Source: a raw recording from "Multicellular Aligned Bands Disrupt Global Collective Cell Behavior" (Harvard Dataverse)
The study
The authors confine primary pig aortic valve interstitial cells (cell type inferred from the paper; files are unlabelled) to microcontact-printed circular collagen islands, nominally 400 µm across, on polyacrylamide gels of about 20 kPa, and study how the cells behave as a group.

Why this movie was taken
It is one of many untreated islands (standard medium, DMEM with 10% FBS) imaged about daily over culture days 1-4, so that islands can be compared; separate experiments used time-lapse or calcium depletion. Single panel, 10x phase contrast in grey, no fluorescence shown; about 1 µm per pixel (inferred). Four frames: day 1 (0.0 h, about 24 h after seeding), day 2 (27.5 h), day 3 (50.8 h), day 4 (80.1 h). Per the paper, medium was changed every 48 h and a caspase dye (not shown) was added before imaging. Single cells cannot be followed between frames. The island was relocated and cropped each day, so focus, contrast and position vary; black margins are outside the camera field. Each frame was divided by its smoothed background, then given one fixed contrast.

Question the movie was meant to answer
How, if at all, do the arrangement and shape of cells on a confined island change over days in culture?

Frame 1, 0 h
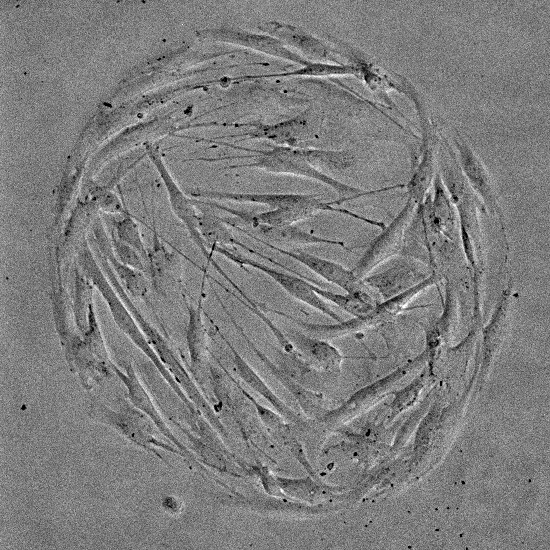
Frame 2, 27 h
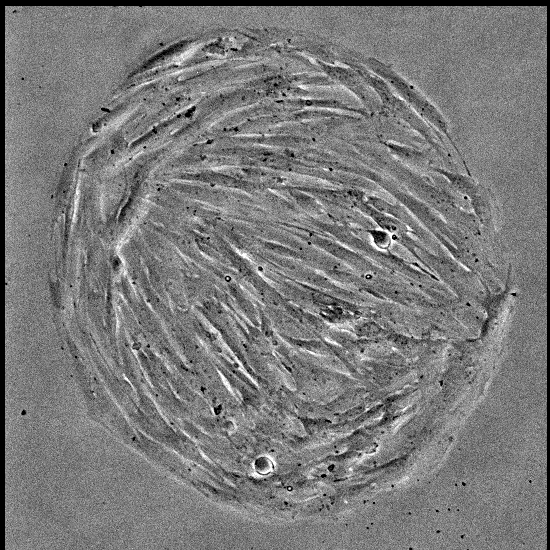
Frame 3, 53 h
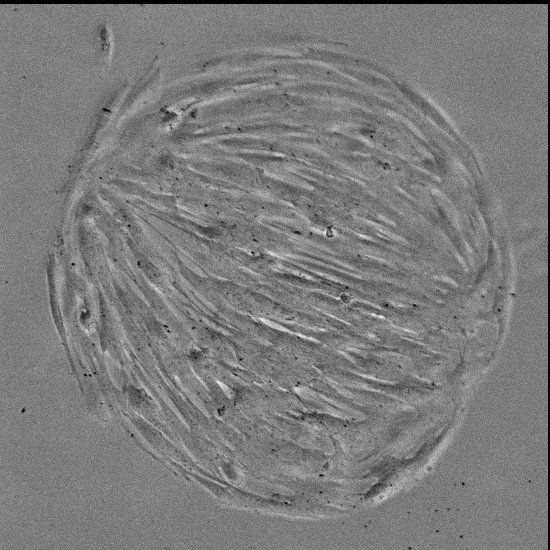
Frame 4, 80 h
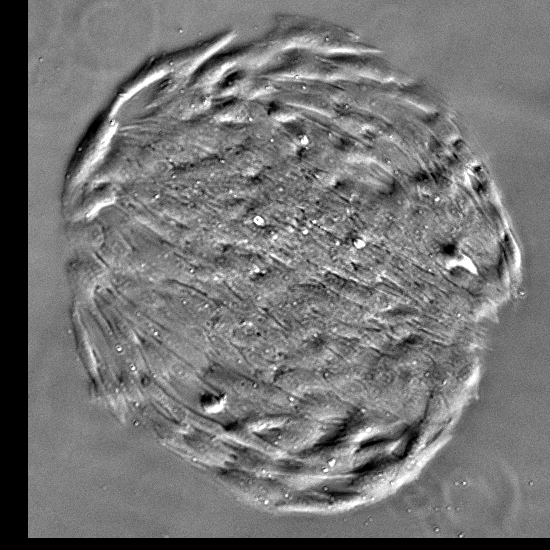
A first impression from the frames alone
The site of the later edge indentation is already marked by a kink and frayed spur at 27 h. Frames: at 27 h streams converge on a dark kink at the right edge, with a short frayed spur projecting along the border. At 53 h the stream end is in the same region and the rim is faint there. At 80 h the edge is ragged and withdrawn by about 25-30 µm. Inference: end-on cells may concentrate traction on a short stretch of border and progressively peel it. Alternatively, poor collagen printing there could have caused both the convergence and the withdrawal, reversing the causal order.

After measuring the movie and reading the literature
Cell-island edge retreats at one stream end
On one collagen island, the edge that pulled in by about 25-33 µm on day 4 lies where a stream of cells had met the rim end-on on day 2, but the stream's other end did not predict edge loss and only one of three other islands looked similar.

The cause of this edge loss is untested: no force, collagen, inhibitor or death signal was imaged. The test that could be run, whether stream ends present before the loss predict it, came out against the idea overall.

On this island, spindle-shaped cells (valve interstitial cells, by the paper) form a rim along the border, and an interior stream crosses the disc and meets the rim at two poles. At the right pole on day 2, cells converge on a dark kink with a short spur. By day 4 the border there is ragged and set inward.

I aligned the days on debris stuck to the bare gel (rms 0.3-0.7 px; day 4 has landmarks on one side only). A speck just outside the notch stayed within about 6 px, so cropping did not make it. The border there stood at 227-235 px from the centre on days 1-3 and at 193-215 px on day 4, a loss of up to about 33 µm, robust to the tracing threshold. The day-2 kink lay at 207-211 px, so the strip lost is roughly the flat rim band outside it. The first reader's description holds, with corrections: a similar dark cell border was there on day 1, and the edge was still in place at 51 h, so gradual peeling from day 2 is not supported.

Cells covered the site fully on day 1, which argues against an unprinted gap. Weakly held collagen remains possible.

Does a stream end cause the loss? Around the right pole the loss exceeds most other positions (p 0.028 or 0.089 by baseline), but that site was chosen after seeing it. The opposite pole, where it lay on days 2-3, gained ground, and the two poles together predict nothing (p 0.26 and 0.48). The opposite side does retreat, but only where that pole lies on day 4. Another 29 px loss falls where cells run along the rim. Local alignment did not significantly predict loss. Across four islands, 3 of 7 stream ends showed loss by eye: both in 15-1, neither in 17-2, none in 6-2.

Losses over 12 px covered 24% of the perimeter between days 3 and 4, against 8-11% earlier, though day-4 focus differs. The simplest account is late, general retraction or loss of rim cells, one instance of which matches an earlier kink.

The source paper could not be opened; the record does not mention notches. The nearest paper I opened, PMC11285874, describes cells failing and retracting at a printed border on gel. What is left as new is one coincidence on one island. Scoring stream ends on day 2, blind to day 4, across the archive would decide it.

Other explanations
1) Stream-end traction peels the border (first reader): about 0.15. For: right-pole match; both ends in 15-1. Against: at its day 2-3 position (205 deg) the opposite pole gained 7-11 px (p 0.95, 0.93); the two pre-loss poles together do not predict loss (p 0.26, 0.48). Only if the opposite pole is placed at its day-4 position (187 deg) is the pair significant (p 0.011, 0.033), which is not a prediction. Radial alignment on day 2 or 3 versus loss: r -0.17 to 0.31, p 0.06-0.81 over 8 choices. Tangential notch; 17-2 and 6-2 negative. Gradual peeling from 27 h is contradicted by a stationary edge to 51 h.
2) Print fault: an unprinted gap is unlikely (0.03), since cells covered the site to full radius on day 1. Thin or weakly bound collagen is not excluded (about 0.15).
3) Registration, crop or focus artefact: about 0.02 for this notch; higher for the shallow losses elsewhere.
4) Cell death or medium-change wash: about 0.05; cannot be tested here.

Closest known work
PMC11285874 (opened in passages) is nearest: cell aggregates on adhesive micropatterns on polyacrylamide. Same: radial protrusions within about 15 µm of the pattern border cannot be stabilised, retract, and cells detach. Differs: 3D aggregates, repeated retraction cycles, no link to stream ends. Left as new: only the coincidence of one lasting notch with an earlier stream-end junction.
PMC11925399 (opened in passages): regenerating Hydra; rupture holes form at foci of the actomyosin pattern. Same idea of failure at focus points. Differs: whole-animal epithelium, no printed border.
PMC13469578 (opened in passages): model, citing MDCK experiments, of holes opening near topological defects. Differs: interior holes, no edge loss.
PMC8767198 (abstract only): predicts defect positions of spindle cells in confined shapes; nothing on edge loss in the abstract.
PMC10334361 (source): could not be opened.

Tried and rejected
First edge tracer fell into the interior. A path tracer worked at the notch in all frames at its lowest threshold; stricter thresholds fall inward at faint rims elsewhere. The all-island tracer lost the main movie's day-4 right edge and ran outward at debris, so its correlations (r from -0.44 to 0.35, either sign) carry little weight. Brute-force speck matching was ambiguous until the lower-right constellation was identified. The left-top edge speck was mismatched in frame 4 and discarded. My first reading that the opposite pole also retreats was narrowed after a check: it holds only for the pole's day-4 position. A check was a syntax error.

